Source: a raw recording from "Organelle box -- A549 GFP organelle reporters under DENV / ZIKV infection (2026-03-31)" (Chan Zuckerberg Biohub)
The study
Live human A549 lung adenocarcinoma cells, each well carrying one GFP-tagged organelle marker, were imaged in 3D every 6 hours on a spinning-disk confocal, in two uninfected replicate wells, a Dengue-virus well and a Zika-virus well. The collection pairs organelle reporters with label-free phase volumes across conditions.

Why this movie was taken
It is one of 9 Dengue fields filmed with PEX3, a peroxisome marker; 17 uninfected fields (wells A4, B4) serve as comparison. Left panel: GFP-PEX3, maximum projection, gamma 0.7, fixed contrast; the brightest parts can saturate and the projection may not span the cells' whole depth. Right panel: one plane of phase reconstructed from brightfield, same field. Scale 0.352 µm per pixel. Only 4 frames, at 0, 6, 12 and 18 h after the first; filming began a few hours after virus was added, exact delay and dose not given. No channel shows which cells are infected. Cells can move, divide or detach unseen between frames. Bleaching, drift and focus were not corrected. Fields of one well may overlap and are not independent replicates.

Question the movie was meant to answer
In a Dengue-exposed well, do the number, brightness or distribution of peroxisomes, or the cells' shape and density, change over 18 h, and if so how?

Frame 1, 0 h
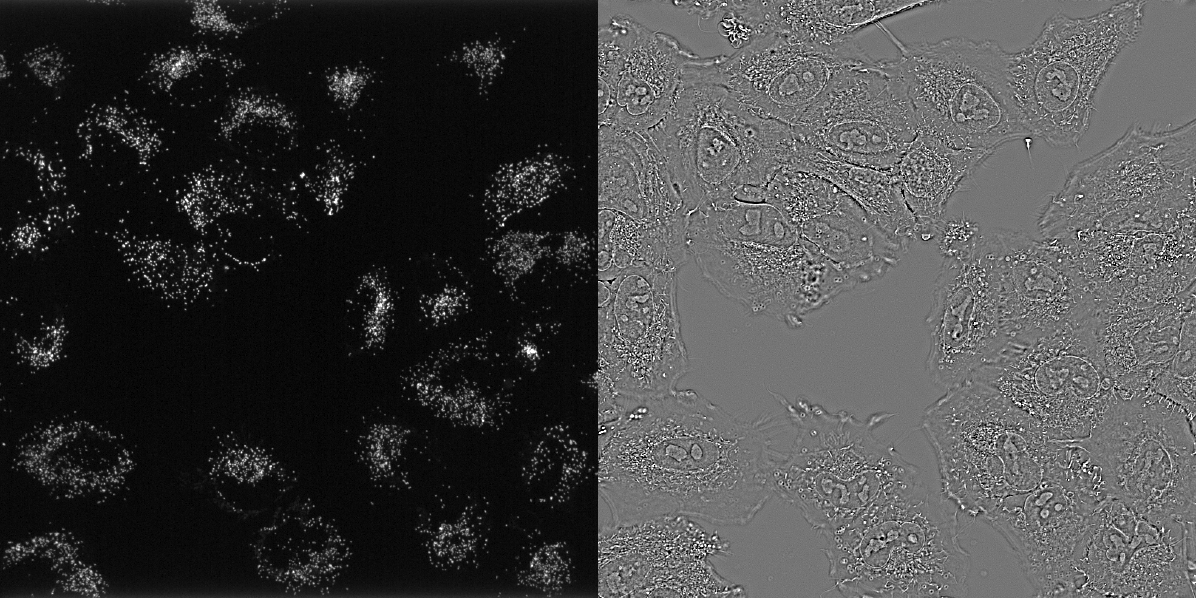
Each A549 cell here keeps a population of peroxisomes, small single-membrane organelles that shorten very-long-chain fatty acids, help make ether lipids and break down hydrogen peroxide. PEX3 sits in their membrane and docks PEX19, the chaperone that delivers new membrane proteins, so GFP-PEX3 marks the organelles but not their enzyme activity. Peroxisomes travel on microtubules, multiply by growth and fission, and are removed by pexophagy. They also carry MAVS, an antiviral signalling adaptor. In other work, Dengue and West Nile capsid proteins bound PEX19, and infected cells lost peroxisomes and produced less type III interferon (PMC6678468), although a Zika capsid mutant unable to bind PEX19 still lowered peroxisome abundance (PMC8874546). The experiment asks whether a similar loss, or a redistribution, develops here.

At this point the cells hold abundant, mostly separate peroxisomes, seen as scattered puncta gathered around or to one side of dark nuclear areas and thinning toward the periphery. Cells already differ: one holds a tight bright cluster, another many dim puncta, and in one of two closely apposed cells above the central gap a single file of peroxisomes curves along the nuclear rim. Such variation could reflect reporter expression or cell shape as easily as infection. The cells are mostly flat and spread in islands around open substrate, with clear nucleoli and ruffled free edges, so there is no widespread rounding or detachment.

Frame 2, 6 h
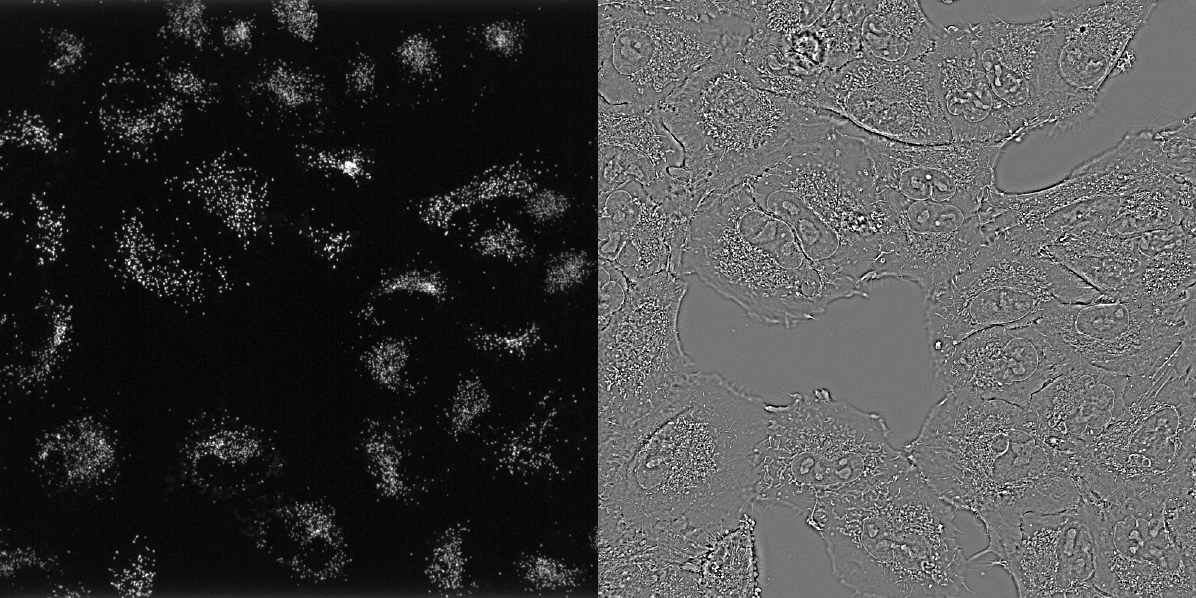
The A549 cells are spreading and packing together while keeping their peroxisomes, so the loss reported in other flavivirus work is not evident here. Cells around the central open patch and the upper-right bay have advanced, and both spaces have shrunk. Some borders are now smooth, concave arcs, probably tensed by actin cables between anchored cells. The field also seems to hold more cells; division and migration into view could both contribute. Two small, closely paired cells right of centre, with peroxisome groups on opposite outer sides of their nuclei, could be recent daughters.

The peroxisomes remain separate puncta, but several cells now carry them as a crescent on one side of the nucleus, and one of the paired cells has a tight, bright cluster. Microtubule motors gathering peroxisomes near the centrosome could produce this, as could crowding that reshapes the cytoplasm. Similar asymmetry was present at 0 h, so it does not identify infection. The earlier arc of peroxisomes is gone, as expected of mobile organelles.

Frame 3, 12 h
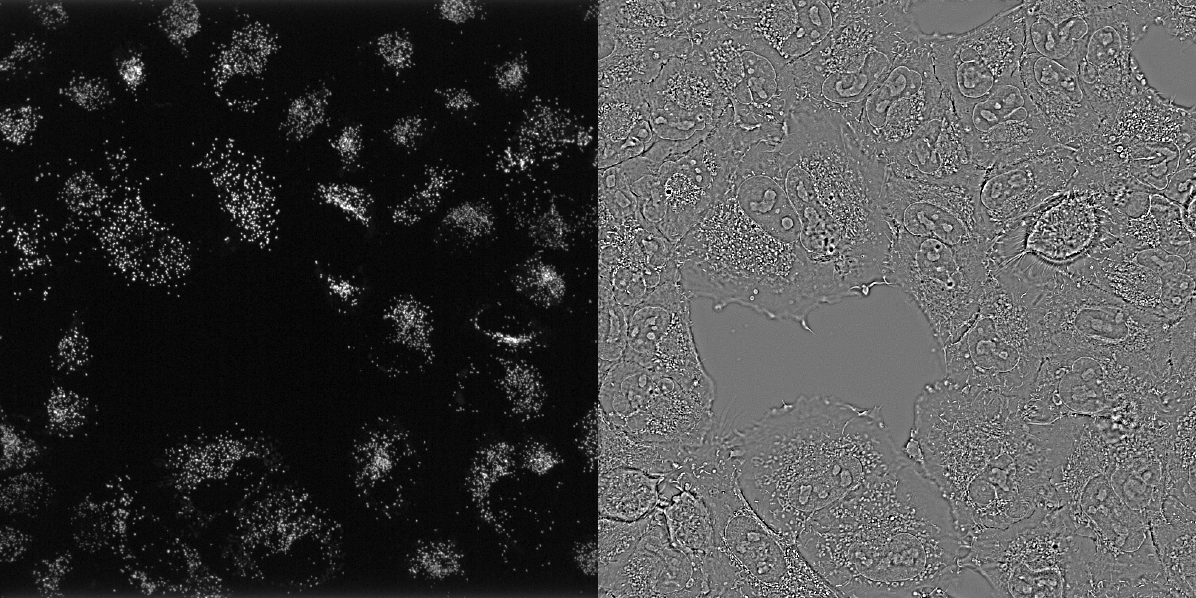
The A549 cells are still filling the field while keeping their peroxisomes, so Dengue exposure has not caused visible loss. They now cover most of the upper-right bay and nearly all of the lower gap, and more nuclei are packed together. The central gap, however, stays at about 2,600 µm²: a broad, fan-shaped cell borders it, but the surrounding edges make no net advance, so closure there has stalled. One cell has rounded up on fibres still attached to the substrate, with somewhat dim peroxisomes scattered through its body. Mitotic rounding fits best, though early detachment is possible. Beyond the lower-left side of the gap, two compact, thick-edged cells sit side by side and could be a pair that has just divided; their peroxisomes look about half as bright as the field's, perhaps because tall cells extend outside the imaged depth. Division therefore probably contributes to crowding, which argues against widespread cell death.

Peroxisome arrangement changes cell by cell. In one right-hand cell, the crescent has tightened into a narrow arc along the nucleus, whereas the bright cluster in the upper paired cell has loosened into a band. That pair still keeps its peroxisomes on opposite outer sides, consistent with sisters. These opposite changes suggest local microtubule transport and cell-shape effects rather than a uniform viral response.

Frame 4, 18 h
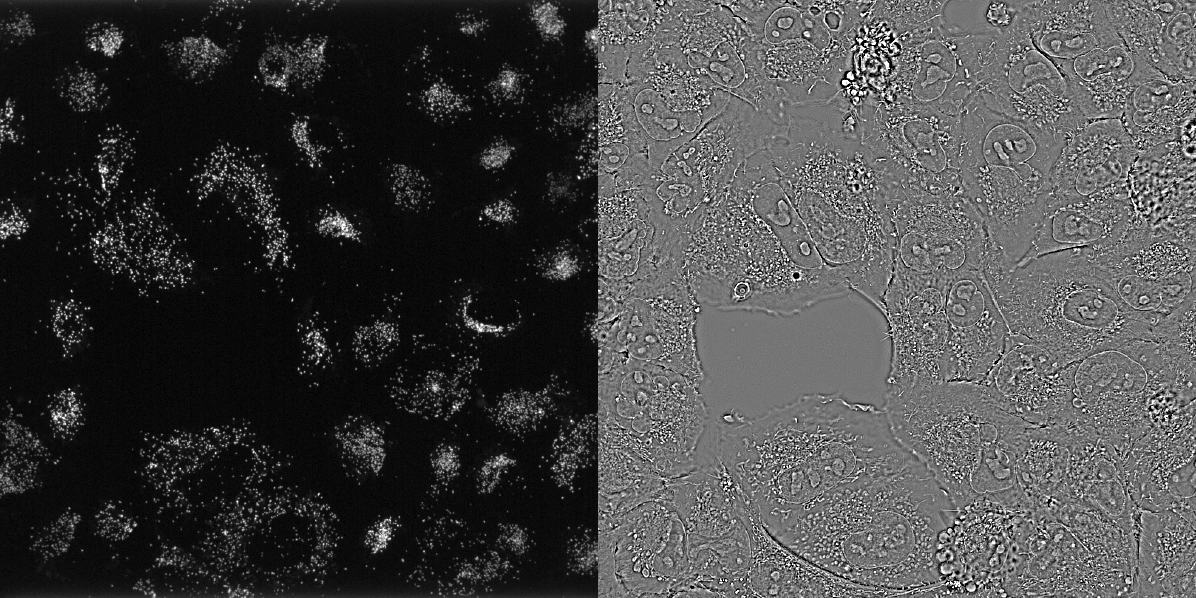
The sheet resumes closing the central gap while a few cells now appear to be dying. Coarse, blebbed, granular bodies of about cell size sit among flat, intact cells, one near the top centre, one at the right side and one where the lower gap used to be, which fits apoptosis or detachment. Peroxisome signal coincides with them, as a ring around a dark hollow in the top one, a compact cluster in the lower one and sparse puncta in the right one, so they are probably cells rather than debris, unless flat neighbours beneath supply it. Dengue could cause this, but so could crowding or ordinary turnover. The rounded cell is gone; two small cells with compact peroxisome clusters lie where it stood and could be its daughters. One blebbed body is also close by, so mitosis is likelier than detachment but not proven.

The surviving cells still carry abundant separate peroxisomes, so no field-wide loss appears by 18 h. The perinuclear crescent has persisted over a similar length of the nuclear rim, but its dense part has shifted by roughly 60° around it. Peroxisomes may therefore stay confined beside the nucleus while the nucleus turns or their microtubule focus moves. In the large cell above the gap, peroxisomes have stretched from an oval into a long arc beside the nucleus. Elsewhere they remain scattered, so distribution varies by cell rather than shifting uniformly. Neighbouring cells have cut the central gap by about a quarter, and its right edge, which made much of the advance, is now a smooth arc.

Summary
A549 cells keep their peroxisomes through growth, fission and pexophagy, and position them along microtubules. GFP-PEX3 marks these organelles' membranes, not their metabolic or antiviral activity. At 0 h, flat cells formed islands around open substrate, with peroxisomes as separate puncta beside or around their nuclei. By 6 h the cells had advanced into the open spaces, and several carried one-sided peroxisome crescents. By 12 h more nuclei were packed together and the outer spaces had nearly filled, but the central gap held its size; one cell had rounded up on its attachment fibres, and a compact pair elsewhere may have just divided. By 18 h the central gap had shrunk again, to about half its 0 h area, and three large, blebbed bodies, probably dying cells, lay among intact ones. Rough bodies at 0, 6 and 12 h showed no clear peroxisome signal of their own and may be debris, whereas those at 18 h coincided with peroxisomes. Two small cells where the rounded cell stood suggest it divided, but a blebbed body also lies close, so its fate is open. Separate peroxisomes persisted throughout, and their arrangement changed cell by cell.

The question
The movie answers this partly. Peroxisomes showed no field-wide loss: detected puncta rose from about 2,700 to 3,250 as cells spread from about 81% to 96% of the field, so their density over cell-covered area stayed near 75 per 1,000 µm² (68 to 77), and typical punctum brightness did not change. A field-wide loss of a fifth should have been visible. Three uninfected fields likewise held their density (71 to 72 per 1,000 µm² at the start, 71 to 77 at 18 h), and two more Dengue fields changed little. Puncta per cell could not be counted reliably, because touching cells and dense clusters merge. Distribution varied among cells: one sharpened into a narrow arc (12 and 18 h), while others stayed scattered; uninfected cells also form crescents. Crowding, gap closure and rounding on attachment fibres occur in uninfected fields too, so none points to Dengue. Large blebbed bodies at 18 h were more numerous here than in those uninfected fields, which had one compact rounded cell or none, but a few fields from one infected well cannot settle a viral cause. Infected cells are unmarked and the dose is unknown. Loss confined to a few infected cells, or developing later, remains possible; in Zika-infected astrocytes the fall in peroxisome proteins was evident at 24 h and stronger at 48 h (PMC6678468).

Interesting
1. A right-hand cell holds its peroxisomes in a thin perinuclear arc at 12 and 18 h, and the dense part moves about 60° around the nucleus between them. A single file hugged another nucleus at 0 h, and crescents occur in uninfected cells, so a viral compartment is not needed; nuclear rotation, or a moving microtubule focus, could explain it. I am fairly sure of the arc, less sure it is the same cell, and unsure of the cause. Minute-scale imaging, then staining for microtubules, ER and Dengue NS3 or dsRNA, would test this.

2. Large cells bordering the gap spread their peroxisomes widely, whereas many crowded cells hold compact groups. Spread area may set organelle layout, and perhaps number. The contrast is moderately clear, though projection could exaggerate clustering. Segmenting cells and counting peroxisomes in 3D, on micropatterns of different size, would test this.

3. At 18 h, GFP-PEX3 signal overlaps the blebbed bodies, as a ring around a dark hollow in the top one and compactly at the former lower gap. Dying cells may retain and condense peroxisomes, or a neighbour beneath may supply the signal. My confidence is low to moderate. The z-stacks, a caspase reporter and viral staining, with many more uninfected fields, could distinguish these.

